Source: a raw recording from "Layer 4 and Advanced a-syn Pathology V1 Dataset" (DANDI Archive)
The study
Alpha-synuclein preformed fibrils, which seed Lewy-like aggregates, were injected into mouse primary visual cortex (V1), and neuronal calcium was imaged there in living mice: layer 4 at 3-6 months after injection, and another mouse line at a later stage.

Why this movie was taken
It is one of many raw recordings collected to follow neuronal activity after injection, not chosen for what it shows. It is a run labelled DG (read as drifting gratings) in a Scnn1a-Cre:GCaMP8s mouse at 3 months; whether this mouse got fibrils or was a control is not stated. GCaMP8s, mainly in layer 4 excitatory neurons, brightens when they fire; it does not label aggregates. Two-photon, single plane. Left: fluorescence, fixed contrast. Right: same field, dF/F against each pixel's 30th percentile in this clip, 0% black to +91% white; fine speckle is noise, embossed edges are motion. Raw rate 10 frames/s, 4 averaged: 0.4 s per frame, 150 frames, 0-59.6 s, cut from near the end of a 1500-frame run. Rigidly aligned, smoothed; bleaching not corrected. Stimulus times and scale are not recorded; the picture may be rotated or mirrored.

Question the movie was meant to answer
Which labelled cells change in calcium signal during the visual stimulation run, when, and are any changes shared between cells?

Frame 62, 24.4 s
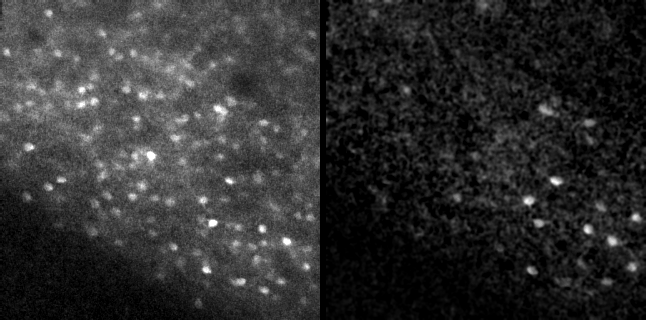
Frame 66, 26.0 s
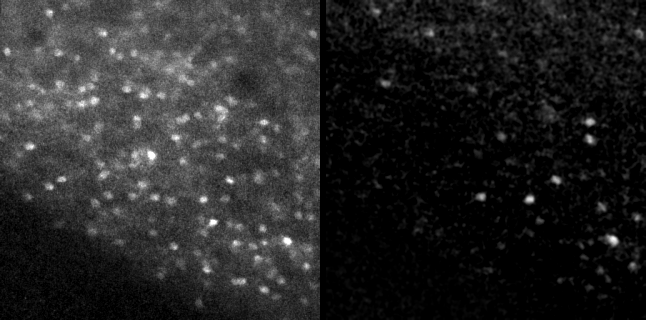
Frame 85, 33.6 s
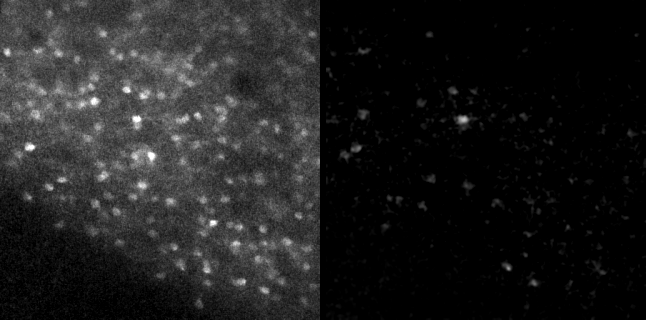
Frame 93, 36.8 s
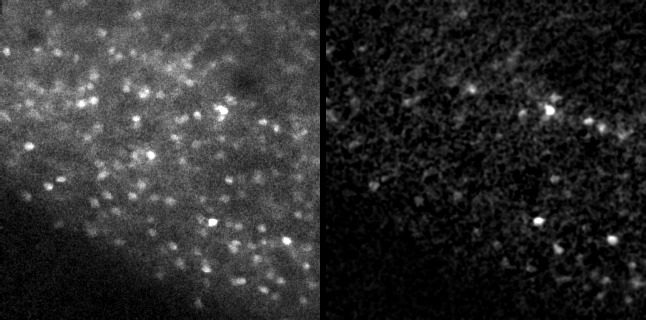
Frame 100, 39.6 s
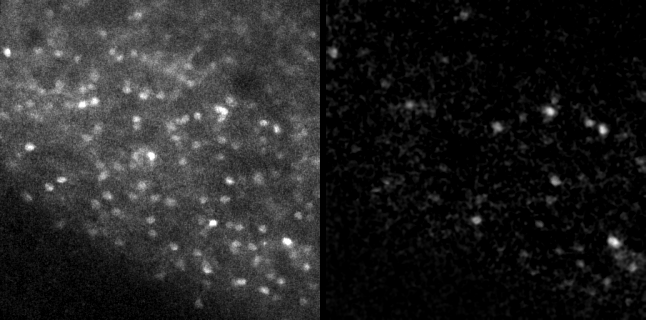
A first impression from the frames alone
The 25 s ensemble appears to return at 49.2 s, with additional members, about 24 s later. The summary places the return of this set near 46 s. In the close-ups, the 49.2 s frame looks at least as complete. The two strong central responders and the distant neuron are raised again. The stacked pair near the vessel, two weaker cells toward the cluster, the neuron between the cluster and the corner, and several faint cells between them are also raised at matching positions. One strong member at 25.2 s is missing at 45.6 s but is among the strongest at 49.2 s. Haze is low at 49.2 s, so a broad brightness rise is not creating the match. Inference: either the ensemble was completed in stages between 46 and 49 s, or a similar stimulus recurred after about 24 s. Several matching members are faint, and frequently active cells will match more often by chance.

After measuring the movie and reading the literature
Same visual neurons light up again, 24 seconds later
In one mouse's visual cortex, 10 of 11 nerve cells that brightened together at about 25 seconds were raised again at about 49 seconds, often more weakly, having come back in two steps about four seconds apart; whether the same picture on the screen caused this is not known.

First, what cannot be tested: grating identity and onset times are not stored, so the claim that a similar stimulus recurred after 24 s remains open.

What is seen: of 11 cells raised at 24-26 s, 10 are raised again at 48-50 s, where shuffles keeping each cell's activity give 2.3. They include two bright central neurons, a stacked pair by the vessel and cells toward the lower-right cluster. One central neuron reads 0.64, 0.08 and 0.84 at 25.2, 45.6 and 49.2 s, as the reader described. But many members return weaker: at a threshold of 0.3 only 3 of 9 are counted (p 0.15), and 46 s then does better, 5 of 9. The threshold-free pattern match favours 49 s and persists in each half field and without the top 20 cells. Motion, brightness drift and haze do not explain it. Smoothing and averaging cannot link distant cells 24 s apart; cutting a 60 s excerpt could make that lag look special.

The return was staged. Eight of 11 members rise most steeply at 43.6-46.0 s and three, including the missing central neuron, at 47.6-48.8 s. All 11 fall in those two windows against 5.4 by shuffle, and 60 of 110 other cells do, though the windows were chosen afterwards.

Onsets have a period of about 4 s in 4 of 6 movies, which I infer to be the stimulus cadence. Dark corners in 4 of 5 other movies share it, so light leak may contribute there; in the main movie they do not. Twenty-four seconds is six such cycles.

Several measurements go against a repeated stimulus. The 24 s match is mainly one episode, not a cycle through the clip, and rise patterns do not match beyond chance (p 0.088). If ordinary cell-to-cell correlations are kept in the null, a match this good somewhere is expected (p 0.99), and this block reaches only p 0.03 uncorrected. Recurring background activity or arousal is therefore a serious rival. The five other movies also show recurrences beyond a cell-shift null but not the stricter one. The same cells could not be followed in the mouse's other two runs.

No paper from this dataset was found. The nearest work opened, PMC11015011, describes grating-evoked V1 ensembles in layer 2/3 with many labelled repeats. One unlabelled recurrence in a mainly layer 4 recording adds little. It is real and ordinary; its cause is unsettled.

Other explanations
1. Correlated ongoing activity or running/arousal, not a repeated stimulus; about 30%. For: no rise-pattern match (p 0.088); a match of 0.50 somewhere is unremarkable if cell covariance is kept (p 0.99; this block p 0.03 uncorrected). Against: the 4 s rhythm and two-step rises. No behaviour record to decide.
2. Chance overlap of frequently active cells or slow trends; about 7%. For: 11 members are above 0.25 for 11-30% of the time, and overlap is not significant at 0.3 or 0.4. Against: rate-kept shuffles, high-pass filtering keeps the 24 s lag at z 5.4-6.4.
3. Motion, focus, haze or screen light; about 3%. Against: checks. For, in part: dark corners show about 4 s in 4 of 5 other movies, so leak or out-of-focus light may feed their rhythm.
4. Fibril-driven synchrony: untestable, treatment not stated; nothing requires it.

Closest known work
Nearest: PMC11015011 (opened at passages). Same: repeated groups of coactive mouse V1 neurons found without stimulus labels during randomly repeated drifting gratings, with small trial-to-trial variability and high orientation selectivity. Differs: layer 2/3, known stimuli, many repeats. What is left as new is only one such recurrence in a Scnn1a (mainly layer 4) recording from a fibril study, with no stimulus labels. PMC8376248 (opened at passages): ensembles from frame-to-frame similarity in spontaneous and grating-evoked layer 2/3 activity, over weeks. PMC4338011 (opened at passages): single-trial V1 population vectors compared with other trials to decode direction. PMC6971207 (opened at passages): Scnn1a layer 4 calcium responses to gratings, about familiarity. PMC8643497 (opened at passages): striatal fibrils, somatosensory layer 2/3, higher whisking-related pair correlations.

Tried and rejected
First maximum-similarity null allowed lags that wrap round the clip ends (null values near 0.95); redone with lags of 12-44 s. My earlier remark that all six best lags are near multiples of 4 s was weak, since two sat on the 12.0 s search limit; replaced by a count of local maxima. Raw lag profiles had slow drift, so high-pass versions were run; a kink at 30 s lag after filtering is treated as a processing effect. A fixed 24 s cycle was rejected, as was a smooth spatial patch as sole cause. Testing the set in the sister runs failed for lack of a shared field. One display-saturated cell (x213,y222) was not used as evidence. The 0.5 px smoothing and 4-frame averaging cannot create co-activity across separate cells 24 s apart, but they blur onset order below about 0.4-0.8 s; the 60 s excerpt, with one recurrence, could make 24 s look special. Raw 10 Hz traces and the full run were not available.

